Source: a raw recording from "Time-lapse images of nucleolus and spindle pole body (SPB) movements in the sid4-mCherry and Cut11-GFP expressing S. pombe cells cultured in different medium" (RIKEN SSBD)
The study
Live fission yeast (Schizosaccharomyces pombe) were grown in five media (YEA with 3% glucose, taken here as the reference; YEA with 0.04% glucose; YEA with 3% glucose and NH4Cl; EMM; EMMG) and filmed to examine how nutrients affect movements in the nucleus. Each medium was imaged on a single day.

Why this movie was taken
It is one of several fields in EMM minimal medium (standard recipe: ammonium as nitrogen source). Green: Cut11-GFP, nuclear envelope. Magenta, taken about 5 s after green: a red marker of uncertain identity, listed as Sid4-mCherry (SPB) but probably nucleolar, as the body is about 1 µm wide. Overlap is white; cell bodies are faint background. Single panel, 512 x 512 px, 0.16 µm per pixel; 61 frames, 30 s apart, 0 to 30 min. Maximum projection of 41 planes 0.2 µm apart, lightly smoothed, so depth is lost and envelopes can look like mottled discs. Sixteen wholly black frames are missing time points. Contrast is fixed for this movie alone; no bleaching or drift correction. No stimulus is recorded; temperature and time in medium are unknown. The field was not chosen for any event.

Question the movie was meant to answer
How, if at all, do the nuclear envelope and the red-marked body move or change over 30 min in cells grown in EMM?

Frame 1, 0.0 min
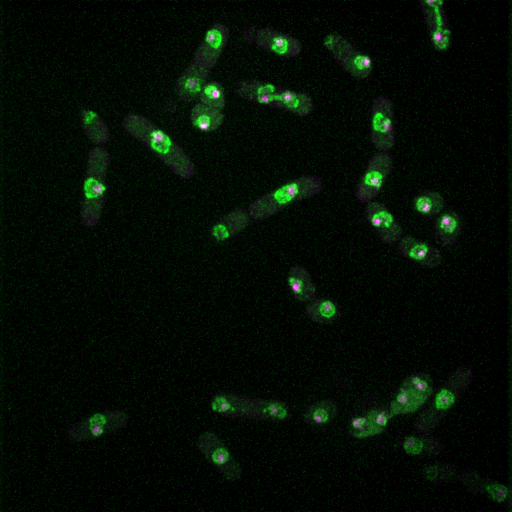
These fission yeast cells each enclose their chromosomes in a nuclear envelope that stays largely intact through mitosis. Cut11-GFP, a transmembrane nucleoporin, outlines it at nuclear pores and, as known from other work, also gathers at the spindle pole bodies in mitosis. In interphase, microtubules pushing against the cell tips keep the nucleus near mid-cell; in anaphase, the spindle stretches it into a dumbbell that resolves into two daughter nuclei. The movie asks how far the envelope and red-marked body move in 30 min in EMM; one field alone cannot show a nutrient effect.

The population is asynchronous and growing. Most cells are in interphase, with one roundish envelope and usually one red body to one side of the nucleus. Short cells lying in pairs are probably recently separated sisters. One cell in the upper middle is in anaphase: a short, thin envelope bridge joins two lobes about 4 µm apart, each with a red body at its bridge-facing side. Spindle poles should sit at the outer ends, so this position, like the body's width, favours late-segregating nucleolus over Sid4. A nucleus cut by the top edge is further on, its two red bodies about 6 µm apart at the ends of a longer bridge. In a long lower cell, two nuclei lie near opposite ends without a visible bridge, so nuclear division is probably complete but cell separation is not.

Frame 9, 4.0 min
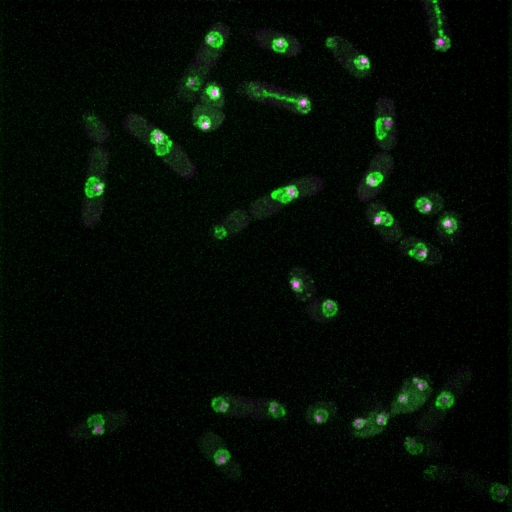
The upper-middle cell is driving its two daughter nuclei apart: the lobe centres separate from roughly 4 to 8 µm in 4 min, about 1 µm/min. That fits anaphase B, when, as known from other work, kinesins slide overlapping spindle microtubules apart inside the closed nucleus; wild-type fission yeast spindles there elongate at about 1.2 µm/min (PMC8205488). The lobes shrink as the Cut11-marked bridge lengthens and thins, probably because envelope is drawn into it; the bridge stays continuous. The clearer red body travels with its lobe but stays toward the bridge side, again more like trailing nucleolus than a leading spindle pole. Its sister fades from view, perhaps out of the imaged depth. The nucleus at the top edge keeps its thin bridge.

Most interphase nuclei hold their positions, but two change shape: one elongates along its cell and another, in a long cell, becomes two-lobed. Microtubule forces probably deform them; without separating lobes or distinct Cut11 pole spots, mitotic entry is not shown.

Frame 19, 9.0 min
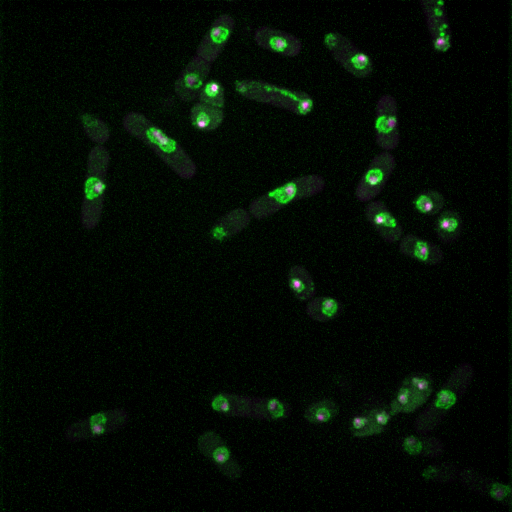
Anaphase B is nearing its end in the upper-middle cell. The daughter nuclei reach about 10.5 µm apart but separate more slowly, at roughly 0.3 µm/min after 5.5 min compared with about 0.7 µm/min just before, probably because the lobes now lie near the cell tips. The envelope bridge bows toward one side, perhaps because the spindle inside buckles. Its stretch toward the fainter lobe is too dim to tell whether it is intact.

The dividing nucleus at the top edge is further on: between 5.5 and 9 min its continuous Cut11 bridge becomes separate clumps. In other work, nuclear pores and envelope in the bridge disassemble locally, letting the spindle come apart and the daughters seal; that probably happens here.

In interphase, a stretched nucleus in a cell on the right rounds up again, supporting reversible microtubule forces. The two-lobed nucleus straightens along its long cell and its red body elongates too; early mitosis is possible but unproven.

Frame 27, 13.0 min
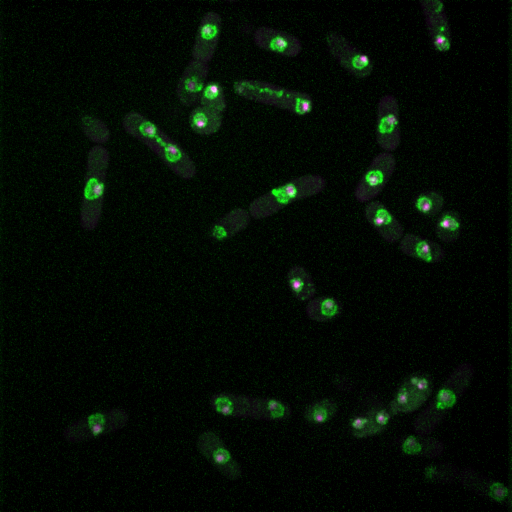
The nucleus in the long upper-left cell is dividing, which settles the doubt at 9 min: its stretching was spindle-driven mitosis. By 10.5 min the envelope has pinched into two lobes about 3.3 µm apart. By 13 min they are about 5.4 µm apart, roughly 0.8 µm/min, joined by a Cut11-marked bridge and consistent with anaphase B. The elongated red body becomes two, one per lobe. Division of a broad body along the nucleus strengthens the nucleolar identification.

The upper-middle cell has finished elongating, with its daughters still about 10.5 µm apart. Its bridge breaks into beads, and a gap opens beside the brighter nucleus by 12.5–13 min. Local envelope disassembly probably releases the spindle and lets this daughter seal. At the top edge, most bridge clumps have gone, as though that remnant is being cleared.

A cell near the top that holds a nucleus at each end abruptly loses one of them and the far end of that half from view between 10 and 10.5 min; its sister half has probably hinged away out of the imaged depth as the two separate. In the central long cell, the envelope pushes a narrow projection out until 10 min, then shortens it into a knob opposite the red body, probably as microtubule force at the spindle pole body relaxes.

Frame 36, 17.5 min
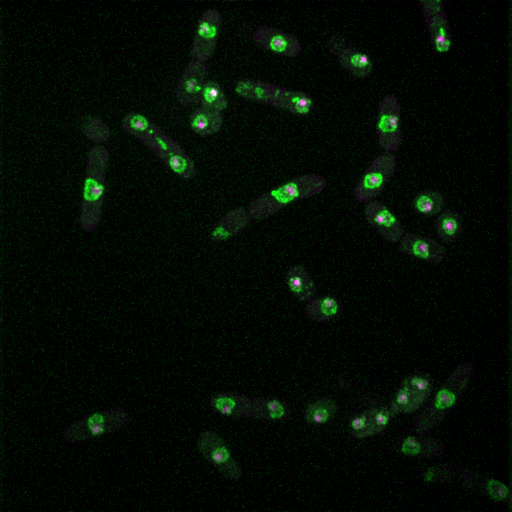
The upper-left cell carries anaphase B close to completion. Its spindle moves the daughter nuclei from about 5.4 to 9 µm apart at a fairly steady 0.8 µm/min, and the two lobes become round as they near opposite cell tips. The Cut11 bridge stays largely joined as it thins until 16 min. By 17.5 min only a central rod and small beads remain, with gaps beside both daughters. This repeats the sequence in the upper-middle cell and probably reflects local envelope disassembly and resealing; Cut11 cannot show whether the membrane or spindle has also parted. Each daughter keeps one red body.

The upper-middle cell no longer elongates. Its bridge is reduced to sparse clumps, one lying against the brighter nucleus, perhaps being reabsorbed. At the top edge, a Cut11 streak now extends from the nucleus toward mid-cell, so clearance there is not as simple as my last note suggested.

The central nucleus merges its irregular lobes into one body but keeps a pointed tip opposite the red body, consistent with continuing microtubule force. Most other interphase nuclei barely move.

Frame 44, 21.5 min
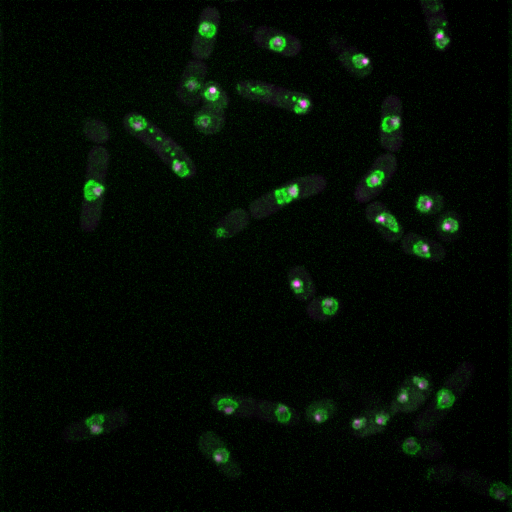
The long lower cell that had finished nuclear division is probably completing cell separation. Its nuclei stay about 8 µm apart until 20 min; by 21.5 min the right half has shifted outward and tilted, leaving a kink between the halves and about 8.8 µm between nuclei. In other work, sisters hinge apart abruptly once the septum is digested and turgor rounds out their new ends.

The upper-left cell ends anaphase B: its daughters slow from 9 to about 10 µm apart by 20 min, then hold. The central bridge rod breaks into a row of beads by 21.5 min, so Cut11 remnants outlast elongation. Beads near the upper-middle nucleus remain distinct, giving no support to my reabsorption idea, while the top-edge streak shrinks to a dot.

Between 20 and 21.5 min, one interphase-like nucleus on the right stretches along its cell, away from its single red body, while the central nucleus loses its point. Microtubule forces at the spindle pole body could explain both; early mitosis remains possible in the former.

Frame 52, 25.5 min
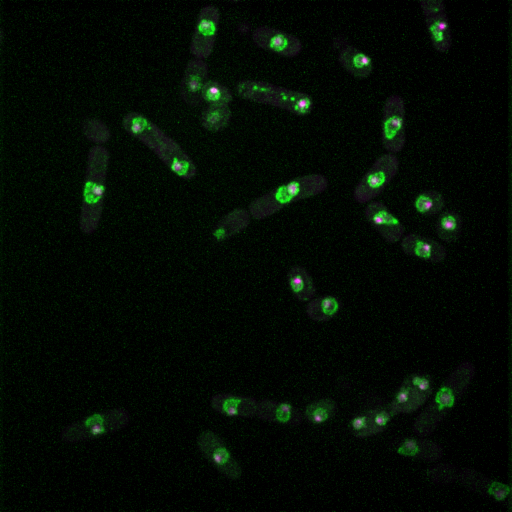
The upper-left cell is clearing the Cut11 remnants between its daughter nuclei: the row of beads thins from 21.5 min, and by 25–25.5 min only isolated spots remain close to the nuclei. With elongation over, the nuclei settle back slightly, from about 9.9 to 9.3 µm apart, probably because no spindle now holds them at the tips. The upper-middle cell still has two groups of beads more than 12 min after its bridge broke, so clearance time differs between cells. Dispersal, degradation or return to a nucleus could each remove the remnants; these frames do not distinguish them.

The stretched nucleus on the right pushes out a narrow tip by 23 min, nearly retracts it by 24 min and extends it again by 25 min. This reversal favours changing interphase microtubule forces over spindle elongation. The tip lies opposite the red body, where, in other work, the spindle pole body sits relative to the nucleolus.

In the top-edge daughter, the red body moves about 1.9 µm toward mid-cell between 22.5 and 25 min, just over 1 µm of it in the last minute. The envelope's centre follows by about 1.5 µm while reshaping, so the whole nucleus shifts after division. A round cell near the upper left loses its envelope outline and red body, but its cytoplasm dims too, so it has probably moved out of the imaged depth.

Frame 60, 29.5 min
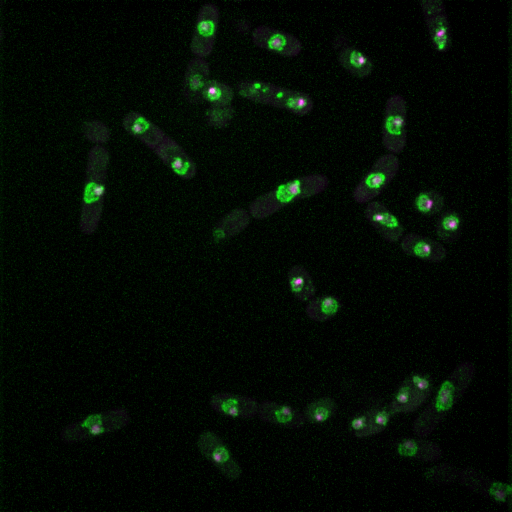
The lower-right nucleus is probably beginning anaphase. After staying about 3.5–4 µm long until 26 min, it lengthens along its cell to 4.4 µm by 27.5–28.5 min and 5.1 µm by 29.5 min, while its width falls from about 3.1 to 2.6 µm. An elongating spindle would do this; microtubule pushing remains possible, because interphase envelopes also lengthen and the red body has only begun to stretch.

The dividing cells are finishing cleanup of their Cut11 remnants at different rates. The upper-left cell has no distinct spots left between its daughters from 26 min, and these sit about 9 µm apart. The upper-middle cell still holds a few after 16 min, but the two beads nearest its brighter nucleus become one by 28 min and stay separate from that nucleus. They probably coalesce, though loss of one bead or overlap in the projection could look the same.

The top-edge daughter's red body moves back from mid-cell by about 1 µm between 26 and 27.5 min, so its earlier shift was reversible, and repeats a smaller excursion by 28.5 min. The stretched nucleus on the right absorbs its narrow tip into a broader elongated body without dividing, further favouring interphase microtubule forces. Its neighbours' envelope points vanish within about 1 min, and the central nucleus smooths its groove. Most other interphase nuclei change shape more than position.

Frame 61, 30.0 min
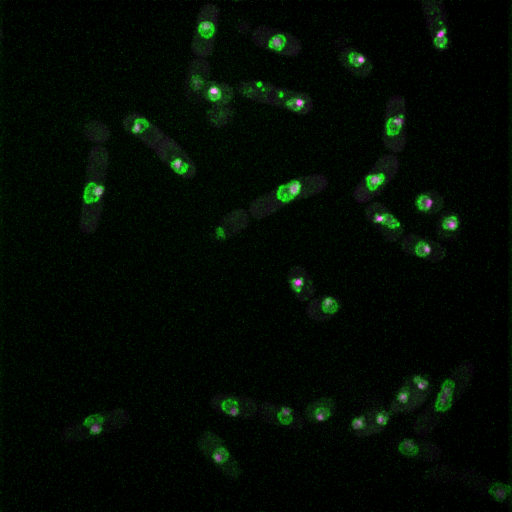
The lower-right nucleus is most likely in anaphase. In this half-minute it lengthens again, from about 5.1 to 5.5 µm, at a pace like that of the upper-left anaphase, and its red body stretches along the same axis from about 2.0 to 2.8 µm, nearly twice its usual length. The upper-left nucleus looked the same at 9 min (5.8 µm long, red body 2.9 µm), a minute before its red body split. No other undivided nucleus here shows such a stretched red body, even when its envelope exceeds 5 µm. Missing Cut11 pole spots are no argument against this, because in other work Cut11 leaves the poles by anaphase B (PMC2953530). The movie ends before two lobes form, so division is not shown.

The top-edge daughter gathers its envelope into a rounder body beside the red body, another reversible post-mitotic rearrangement. In the upper-middle cell, the Cut11 beads persist and the one nearest the brighter nucleus is still separate, so clearance outlasts the movie.

Over 30 min, then, most interphase nuclei in this field hold their place while their envelopes bulge and relax within minutes, probably under microtubule forces, and the red body usually moves with its nucleus. Sustained, large movement comes from anaphase, at up to about 1 µm/min. The red body's width, stretching and division between daughters favour nucleolus. Whether EMM alters any of this needs the other media.

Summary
Fission yeast divide inside a largely closed nuclear envelope: the spindle stretches it, the bridge is dismantled, the daughter nuclei round up, then the cell separates. Asynchronous cells here show most of these stages. The upper-middle cell moves its daughters from about 4 to 8 µm apart by 4 min, slows after 5.5 min and stops near 10.5 µm. The upper-left nucleus becomes two-lobed by 10.5 min, elongates at about 0.8 µm/min, reaches about 10 µm by 20 min, and its daughters then settle back to about 9 µm. Cut11-marked bridges fragment in the top-edge cell by 9 min, the upper-middle cell by 13 min and the upper-left cell by 17.5 min, probably through local envelope disassembly. The long lower cell hinges at 20–21.5 min, probably as its sisters separate. The lower-right nucleus and its red body stretch from about 27.5 min, most likely entering anaphase as the movie ends. Interphase nuclei mostly keep their positions while their envelopes push out and retract points, probably under microtubule forces. The red body, more likely nucleolus than spindle pole, divides between daughters and usually moves with its nucleus.

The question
The movie answers partly. It describes movement in EMM clearly: compare 0, 9, 17.5, 25.5 and 30 min. Most interphase nuclei stay in place but change shape within minutes, and the red body keeps roughly its side of the nucleus. Anaphase causes the large sustained movements, while one post-mitotic red body moves about 1.9 µm toward mid-cell (22.5–25 min) with its nucleus and most of the way back by 27.5 min. The movie cannot show whether EMM changes any of this, because it has no reference medium and each medium was filmed on one day. Projection, missing time points, uncorrected drift and the uncertain red marker limit finer measurement, including true spindle pole motion.

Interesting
1. Cut11 remnants are nearly gone about 9 min after the first bridge gaps in the upper-left cell (16–25.5 min) but persist about 17 min in the upper-middle cell. Gaps first appear beside daughters, leaving a central rod in the former; a dividing cell in another EMM field does the same. Clearance may vary between cells; the difference is clear, but from two cells. In other work, pore dismantling at the anaphase midregion triggers local envelope breakdown and then spindle disassembly (PMC11148042). Imaging Cut11 with a membrane marker, other nucleoporins and a nuclear import reporter would show what breaks, and when nuclei seal.

2. Some interphase envelopes extend and retract tips opposite the red body (right-hand cell, 23–25 min). Microtubules at the spindle pole body could pull or push there; moderately likely. Labelled tubulin and a verified pole marker, with and without the microtubule drug MBC, would test this.

3. The lower-right nucleus lengthens from under 4 to about 5.5 µm by 30 min while its red body doubles in length, as the upper-left nucleus did a minute before its red body split. Envelope length alone also rises and falls in interphase, but a stretched red body was seen only in nuclei about to divide, so anaphase is likely. Longer imaging with labelled tubulin would decide.

